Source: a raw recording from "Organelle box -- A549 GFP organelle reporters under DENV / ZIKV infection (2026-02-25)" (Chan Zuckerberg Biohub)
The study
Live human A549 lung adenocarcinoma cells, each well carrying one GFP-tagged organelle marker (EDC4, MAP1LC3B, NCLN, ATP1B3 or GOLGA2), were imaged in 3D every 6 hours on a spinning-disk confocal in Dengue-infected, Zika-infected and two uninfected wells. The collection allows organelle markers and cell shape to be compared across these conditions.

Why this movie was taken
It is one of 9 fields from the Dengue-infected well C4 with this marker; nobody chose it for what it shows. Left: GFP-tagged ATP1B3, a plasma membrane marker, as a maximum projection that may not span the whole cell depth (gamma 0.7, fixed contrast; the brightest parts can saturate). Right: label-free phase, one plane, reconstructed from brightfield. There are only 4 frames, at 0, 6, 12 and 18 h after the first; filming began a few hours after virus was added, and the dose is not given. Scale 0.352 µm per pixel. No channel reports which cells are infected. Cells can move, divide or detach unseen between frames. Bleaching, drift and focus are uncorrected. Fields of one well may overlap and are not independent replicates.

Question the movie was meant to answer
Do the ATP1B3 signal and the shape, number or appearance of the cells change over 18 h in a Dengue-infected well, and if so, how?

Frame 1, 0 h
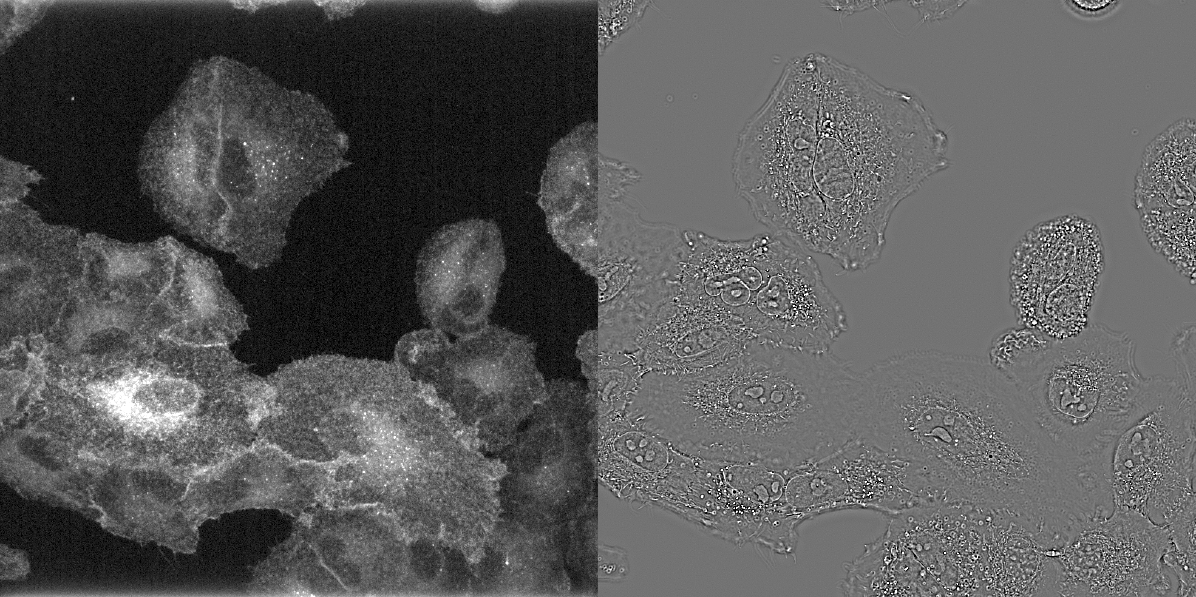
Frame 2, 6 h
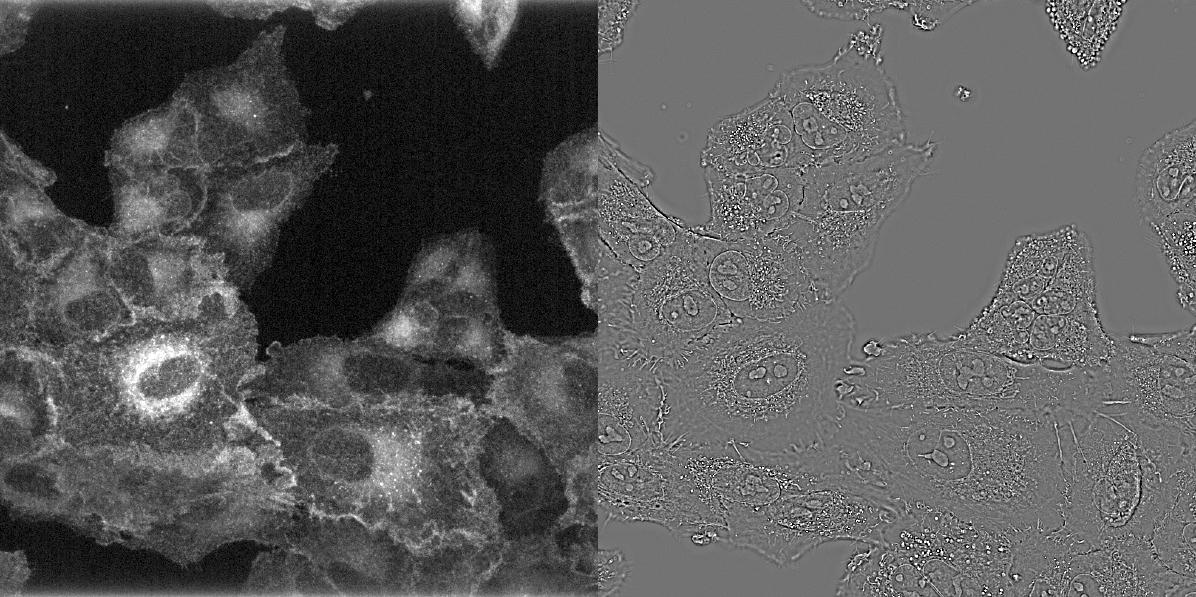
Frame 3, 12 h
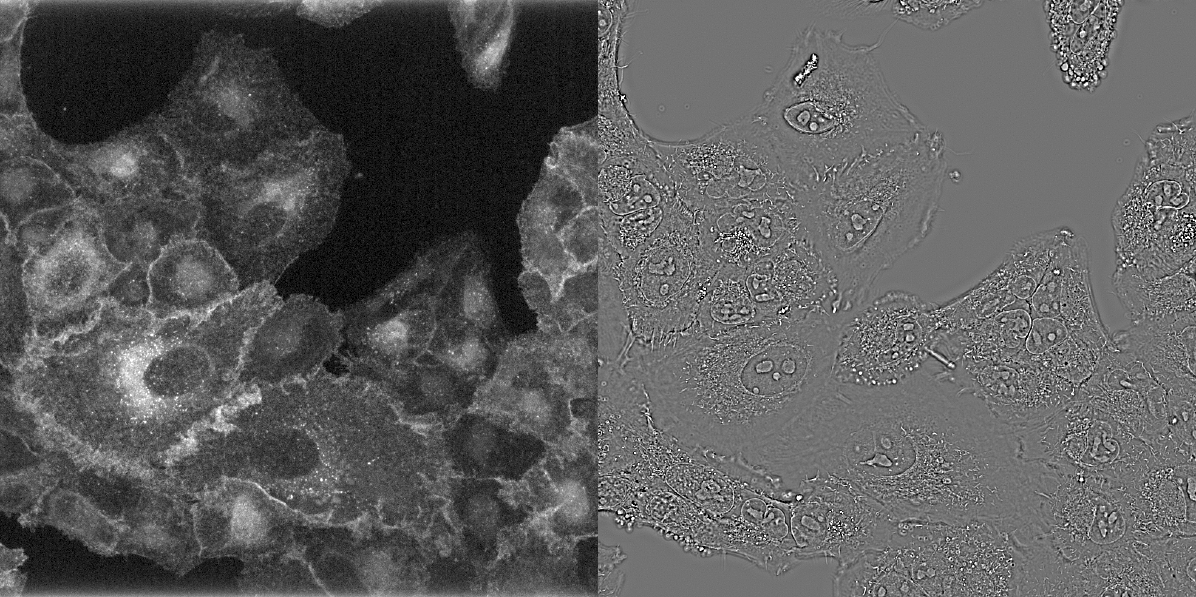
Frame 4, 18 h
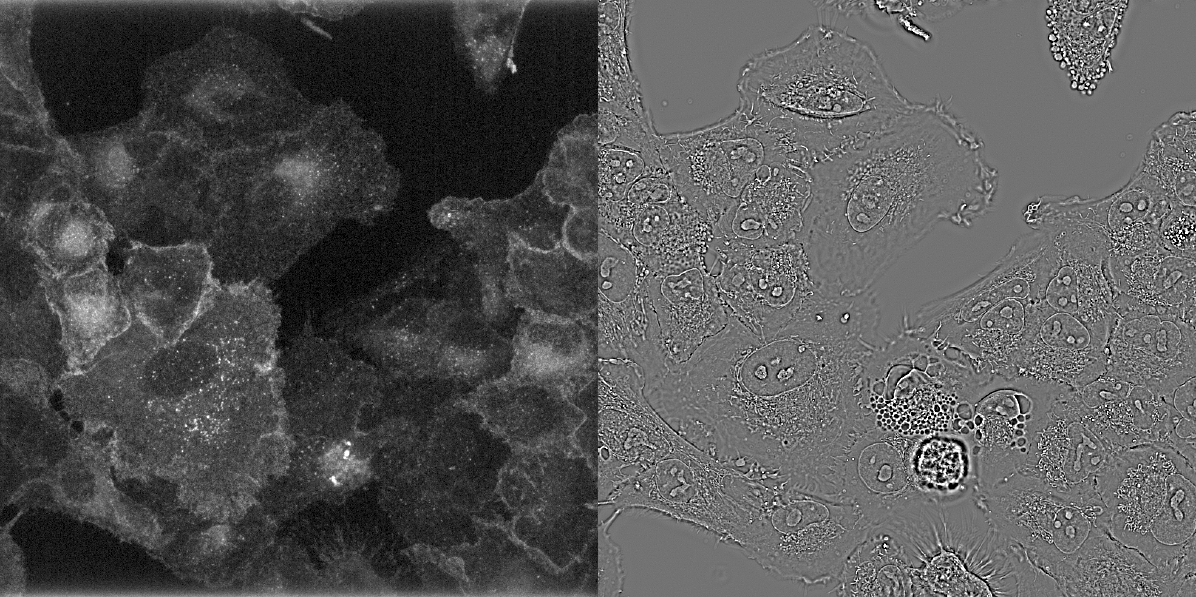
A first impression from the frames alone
ATP1B3 falls abruptly across the field between 12 and 18 h while most cells stay attached. The frames show most surfaces much dimmer at 18 h than at 12 h, after little change before; my earlier measurement put this at about 40% in 6 h, to roughly half the starting level. Two other fields of this well fall similarly, and uninfected fields lose at most about a sixth over the same interval. Nuclei and spreading stay largely intact, so general death does not explain it. Dengue is known to repress host translation, but reduced synthesis alone may be too slow, so I infer that surface pumps are also internalised or degraded. Lost Na,K-ATPase would change ion balance and cell volume. Flattening of cells or a well effect could also contribute.

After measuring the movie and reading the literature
Cell-surface pump signal fades in virus-infected wells
In all four fields examined from one Dengue and one Zika well of human lung cells, the glow of a tagged sodium-pump subunit fell to about half per unit area over 18 hours, which two uninfected fields did not show; the cause is untested, but infected cells making less new host protein is the likeliest reason.

What is missing comes first: there is one well per virus, no marker of infected cells, no full-depth sum and no measure of protein synthesis or surface half-life. Cause is therefore inferred.

ATP1B3, the beta3 subunit of the sodium pump, marks the plasma membrane. In this field mean signal over cells was 211, 197, 179 and 117 at 0, 6, 12 and 18 h, and a phase-drawn mask agrees. Summed signal went 1.00, 1.02, 1.06, 0.69, so spreading a constant projected signal does not explain it. In 87 fully covered tiles, 89% are dimmer; by eye-placed boxes, 6 of 7 cells.

The 18 h fall occurs in 4 of 4 infected-well fields (0.45-0.59), including Zika, and not to that degree in 2 of 2 uninfected fields (0.80, 1.04). Hence it is not Dengue-specific. It is abrupt in only 2 of 3 Dengue fields; DENV_8 falls earlier, and its last step (0.81) barely differs from one control (0.86). That control's peripheral band also fell to 0.66 over 18 h. Infected fields started brighter, and end only a little below the two controls. Summed signal separates better (0.58-0.77 against 1.23-1.51), partly because uninfected cells spread more.

The maximum projection could have contributed. It need not scale with total protein, may miss depth, and edges soften in infected fields. In DENV_3 and Zika the thick region fell more than the thin band, as flattening would give; in the main field and DENV_8 it did not. A control with soft edges kept its summed signal, and losses are uneven within a frame. Dead bodies appear at 18 h; they were not counted.

I favour failed replacement of the pump. Dengue represses translation in A549 (the nearest paper opened), Zika stresses the ER in A549 from about 16 h, and immature beta1 halves within an hour of blocked synthesis. Two cells lost perinuclear signal before or more than lamella; a third, poorly placed, did the opposite, and field statistics show no such rule.

The first reader's internalisation or degradation is not shown. Puncta rise only relative to the faded surface; absolute numbers fall, and uninfected cells have them.

The record has no paper. Pump loss is known with other viruses and shutoff with these; loss of ATP1B3 in Dengue or Zika wells was not found. This is a new case of a known kind. Deciding tests: replicate wells, viral antigen stain, membrane-dye-normalised full stacks, surface versus total ATP1B3, and a cycloheximide time course in uninfected cells.

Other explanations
1. Active internalisation or degradation on top of reduced supply: about 17%. FOR: speed in two fields; puncta relative to local signal rise (main 131->224, DENV_3 135->187 per 10^4 µm²). AGAINST: absolute puncta fall (273->175 in main); relative puncta hardly change in DENV_8 over 12-18 h (181->193); uninfected cells carry puncta too.
2. Well, imaging or projection effect (focus or Z range, bleaching, illumination, well history): about 15%. FOR: one well per virus; infected fields started brighter; softer edges at 18 h, most in Zika; the projection may miss part of the depth. AGAINST: steady background; uneven loss within one frame; differing time courses in one well; one control with 4.2 px edges keeps its summed signal.
3. Flattening or spreading only: about 8%. FOR: in DENV_3 and Zika the deep region falls more (0.64, 0.62) than the thin band (0.75, 0.80), so lost thickness may contribute. AGAINST: in the main field and DENV_8 the band falls as much or more (0.62 vs 0.65; 0.71 vs 0.80); covered area changes little from 12 to 18 h.
4. Death or general ill-health: about 5%. FOR: rounded and vacuolated bodies at 18 h. AGAINST: dimmed neighbours keep clear nuclei and spreading by eye; not counted.

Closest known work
Nearest: PMC5225315 (opened, passages): Dengue and Zika repress host translation; Dengue shown in A549 (Fig. S1D), ZIKV MR766 by 18 h in Huh7. Same: viruses, cell line for Dengue, a general cause. Differs: polysomes and puromycin, no ATP1B3 or surface protein level in the passages read. Left as new: loss of tagged ATP1B3 signal over time in living cells of Dengue and Zika wells.
PMC8265652 (opened, passages): ZIKV in A549, ER stress from 16 h and translational shutoff later; no Na,K-ATPase in passages read.
PMC8283768 (opened, passages): beta1 subunit in A549/alveolar cells ubiquitinated, endocytosed and degraded within hours in high CO2. Same: fast beta-subunit loss. Differs: no virus, beta1.
PMC8192048 (opened, passages): review of pump maturation; ER stress lowers surface pump; cites influenza effects. No flavivirus in passages read.
PMC5394420 (opened, passages): review; influenza, interferon-alpha and TRAIL lower pump abundance or activity. Differs: other viruses.
PMC7363852 (opened, passages): pump inhibitors block ZIKV; no pump loss in passages read.
PMC6609633 (opened, passages): ER membrane complex in flavivirus infection; no ATP1B3 found.
PMC9456234 (not opened; abstract): ATP1B3 nearly absent in Emc10-knockout sperm; a lead only.

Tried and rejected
Saturation, threshold and background changes do not create the drop. Flattening alone is insufficient in the main field and DENV_8, but may contribute in DENV_3 and Zika. Puncta do not demonstrate endocytosis. The brightest-1% to median ratio did not generalise a perinuclear-first loss; that pattern rests on two cells, with a third against. The debris spot as an illumination standard failed: the search found other objects in the main movie, and the spot in uninfected2_5 itself fell 612->290 peak. ROI 'D lamella' (0.21) was discounted as likely misplaced. Viewing other9 was refused. Per-cell segmentation, live/dead counts and full-depth sums were not done.

